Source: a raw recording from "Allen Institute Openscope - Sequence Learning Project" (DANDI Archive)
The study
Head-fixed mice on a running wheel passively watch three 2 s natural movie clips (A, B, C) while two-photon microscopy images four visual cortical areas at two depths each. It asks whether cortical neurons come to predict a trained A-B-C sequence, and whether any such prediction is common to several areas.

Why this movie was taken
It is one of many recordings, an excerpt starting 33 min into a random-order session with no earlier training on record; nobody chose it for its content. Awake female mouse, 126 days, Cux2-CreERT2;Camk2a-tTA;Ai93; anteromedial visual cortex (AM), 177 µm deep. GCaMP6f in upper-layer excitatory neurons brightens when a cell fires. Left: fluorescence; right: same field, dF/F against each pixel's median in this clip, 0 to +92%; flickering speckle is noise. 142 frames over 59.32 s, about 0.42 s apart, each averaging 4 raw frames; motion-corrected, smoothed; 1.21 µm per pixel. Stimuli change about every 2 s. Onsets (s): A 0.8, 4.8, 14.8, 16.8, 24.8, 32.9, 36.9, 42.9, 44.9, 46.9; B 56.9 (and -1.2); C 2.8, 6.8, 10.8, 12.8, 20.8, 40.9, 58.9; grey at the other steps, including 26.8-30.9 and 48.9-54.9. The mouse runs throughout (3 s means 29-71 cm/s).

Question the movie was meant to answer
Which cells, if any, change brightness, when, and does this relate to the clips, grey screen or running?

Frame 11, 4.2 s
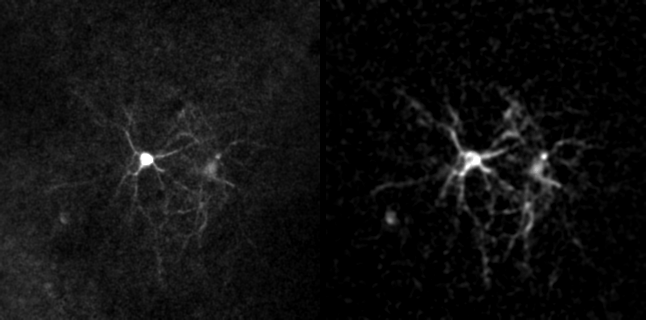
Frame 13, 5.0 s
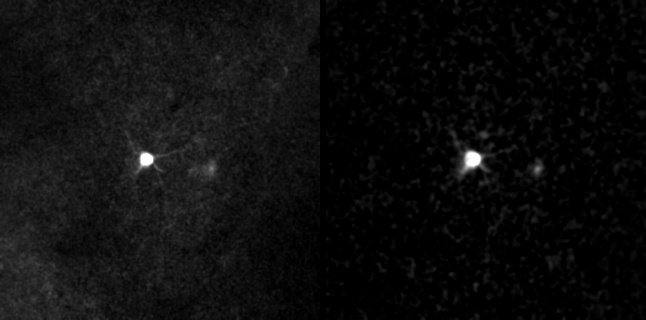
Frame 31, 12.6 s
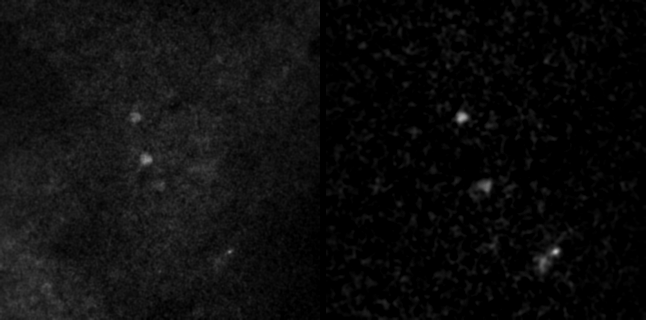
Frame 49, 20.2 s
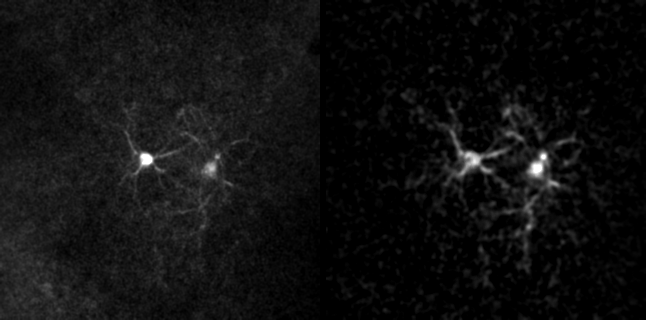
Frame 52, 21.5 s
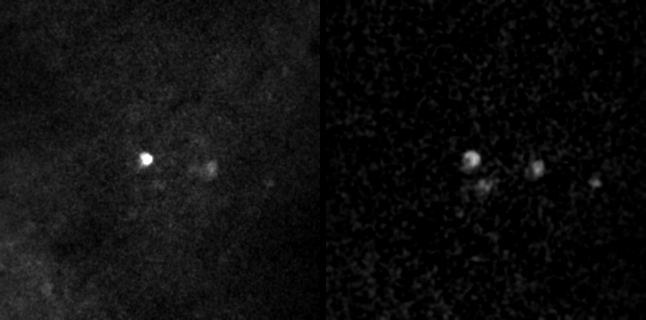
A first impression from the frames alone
Two kinds of burst in one neuron: some fill the whole soma and decay slowly, others leave an unfilled notch and decay fast. Seen in frames: after the bursts at 20.2 and 49.6-50.1 s the soma's dF/F is C-shaped with a dark off-centre notch (20.2, 21.5, 50.1, 50.5, 50.9 s). The notch is also suggested at 18.5 s. The soma falls within about 1-2 s. After the bursts at 4.2, 24.4, 29.9, 32.4 and 55.1 s the soma becomes uniform, and it stays strong for 1-2 s or more after the dendrites have emptied. Display clipping alone does not explain this: the soma is an even disc at modest dF/F at 6.7, 26.9 and 35.3 s, but notched at similar dF/F at 21.5 and 50.9 s. Because dF/F is per pixel, low sensor in the nucleus alone should not make a ring. Established knowledge: nuclear calcium follows cytoplasmic calcium more slowly and depends on how strong or long the activity is; GCaMP that enters the nucleus reports slowly. Inference: only longer or stronger bursts push calcium into the nucleus, so a graded threshold for nuclear calcium may be visible in a behaving animal. Small axial shifts or out-of-focus light mixing could mimic it.

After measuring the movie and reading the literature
Neuron's core lags its rim after bursts
In one very bright mouse visual-cortex neuron, an off-centre part of the cell body, possibly its nucleus, was dimmer than its surroundings at the start of all 7 bursts that could be judged and filled in later after big ones, which a simple slow-following rule explains without two burst types or a threshold.

What could not be tested comes first. There is no nuclear marker, no depth stack and no full-session raw data, and large peaks are clipped in the supplied movie. The claim rests on one neuron, eight bursts and 59 s.

The first reader saw that after some bursts the soma is C-shaped around a dark notch, while after others it is a full, slowly fading disc, and proposed that only strong bursts push calcium into the nucleus. The notch is real: it holds one off-centre place and shows in plain fluorescence. The panel exaggerates it, because the clip median is about 1.6 times true rest and the 92% ceiling whites out large bursts.

There are not two kinds of burst. With background subtracted, the core is below all four surrounding soma spots at 7 of 7 judgeable onsets, large bursts included. In decay it has caught up with the right and top in 4 of 4 large bursts more than in 2 of 2 small ones, but against the left edge the groups overlap. Without background subtraction the bottom spot is not brighter at 5 of 7 onsets, so a closed ring is not shown. Rim decay times nearly touch (1.03-1.06 s small, 1.09-1.61 s large).

A threshold is not needed. A direct term plus a 2 s linear filter of an unsaturated soma-edge signal explains 98.6% of unclipped core variance. The free exponent is 1.02 (bootstrap 0.79-1.59) and 0.95-1.21 with five edge references; synthetic thresholds gave 1.9-3.6. Large bursts predict the small ones (R2 0.90-0.96), yet the core is overpredicted in 3 of 3, so mild supralinearity stays open. A dendrite-driven model, which fitted poorly, found no lag.

That the core is a nucleus is inferred from place and a rest brightness of 0.86 of cytoplasm. Against this, the left edge is as slow as the core (2.3 s): an eccentric nucleus or another slow region. PMC9699699, the nearest paper opened, already links nuclear GCaMP with slow signals; PMC1950097 saw no envelope delay with a dye. What remains is a within-cell example.

Could processing make it? Four-frame averaging (0.42 s) and smoothing blur core into rim and would weaken, not create, a lag; one plane cannot separate depths, and uncorrected axial movement is only weakly excluded. Bursts came from one excerpt. In three other movies no clear filling notch recurred; 11 of 11 somata had slower centres, but neuropil could cause that.

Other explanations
1. Thresholded or strongly supralinear nuclear entry, about 10%: predicts exponent well above 1; measured 0.95-1.21 over five references, bootstrap upper bound 1.59. Consistent overprediction in 3 of 3 small bursts favours it slightly; weak thresholds were not tested. 
2. Slow non-nuclear zone at the left of the soma (perinuclear store, out-of-focus part, overlapping process), about 15%: fits the slow left edge; not separable without a marker or stack. 
3. Axial shift, about 4%: background correlation 0.78 in notch frames, 0.75 in filled frames (mean 0.77, sd 0.024; lowest filled frame 0.68), lateral shifts <=0.2 px. This control was not validated against a known axial shift, so it is weak; the better argument is that 7 of 7 onsets are notched whatever the burst size. 
4. Display only, about 2% as whole cause: it exaggerates contrast, but the notch is in raw fluorescence and rest-normalised data. 
5. Rim indicator saturation, about 5% as main cause: could flatten large peaks; does not predict a slower core at low signal.

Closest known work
Nearest: PMC9699699 (passages opened): nucleus-filled versus nucleus-excluded GCaMP neurons in mouse cortex (N/C >0.8); with prolonged expression, GCaMP6m signals became wider with slower on/off rates; nuclear accumulation also in a GCaMP6f line (Ai148). Same: nuclear indicator goes with slow signals. Left as new: core against rim within one cell, burst by burst, in one Ai93 neuron. 
PMC1950097 (passages opened): cultured hippocampal neurons; calcium crosses the nuclear envelope freely, bursts virtually synchronous in nucleus and cytoplasm at 0.6 Hz imaging. Same: no threshold. Differs: no lag, Fluo-4, in vitro. 
PMC8060029 (passages opened): same genotype among others; only nucleus-excluded neurons recorded. 
PMC5604087 (passages opened): 1 of 7 Cux2;Camk2a-tTA;Ai93 mice had epileptiform events; population events, not nuclear signal. 
PMC2718706 (not opened, listed): nuclear calcium and gene expression.

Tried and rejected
A dendrite-driven single-exponential model fitted worse (R2 0.92 rim, 0.88 core) and drove the nuclear time constant to its lower limit, i.e. found no lag; I set it aside because its rim prediction was poor, but it counts against. Two burst types: rejected, 7 of 7 onsets notched. Centre/edge ratio in other movies: too contaminated. First slow-fraction map failed numerically, redone. Not run: full session and raw 10 Hz frames (not supplied), axial calibration, nuclear marker, relation to clips or running (too few bursts).

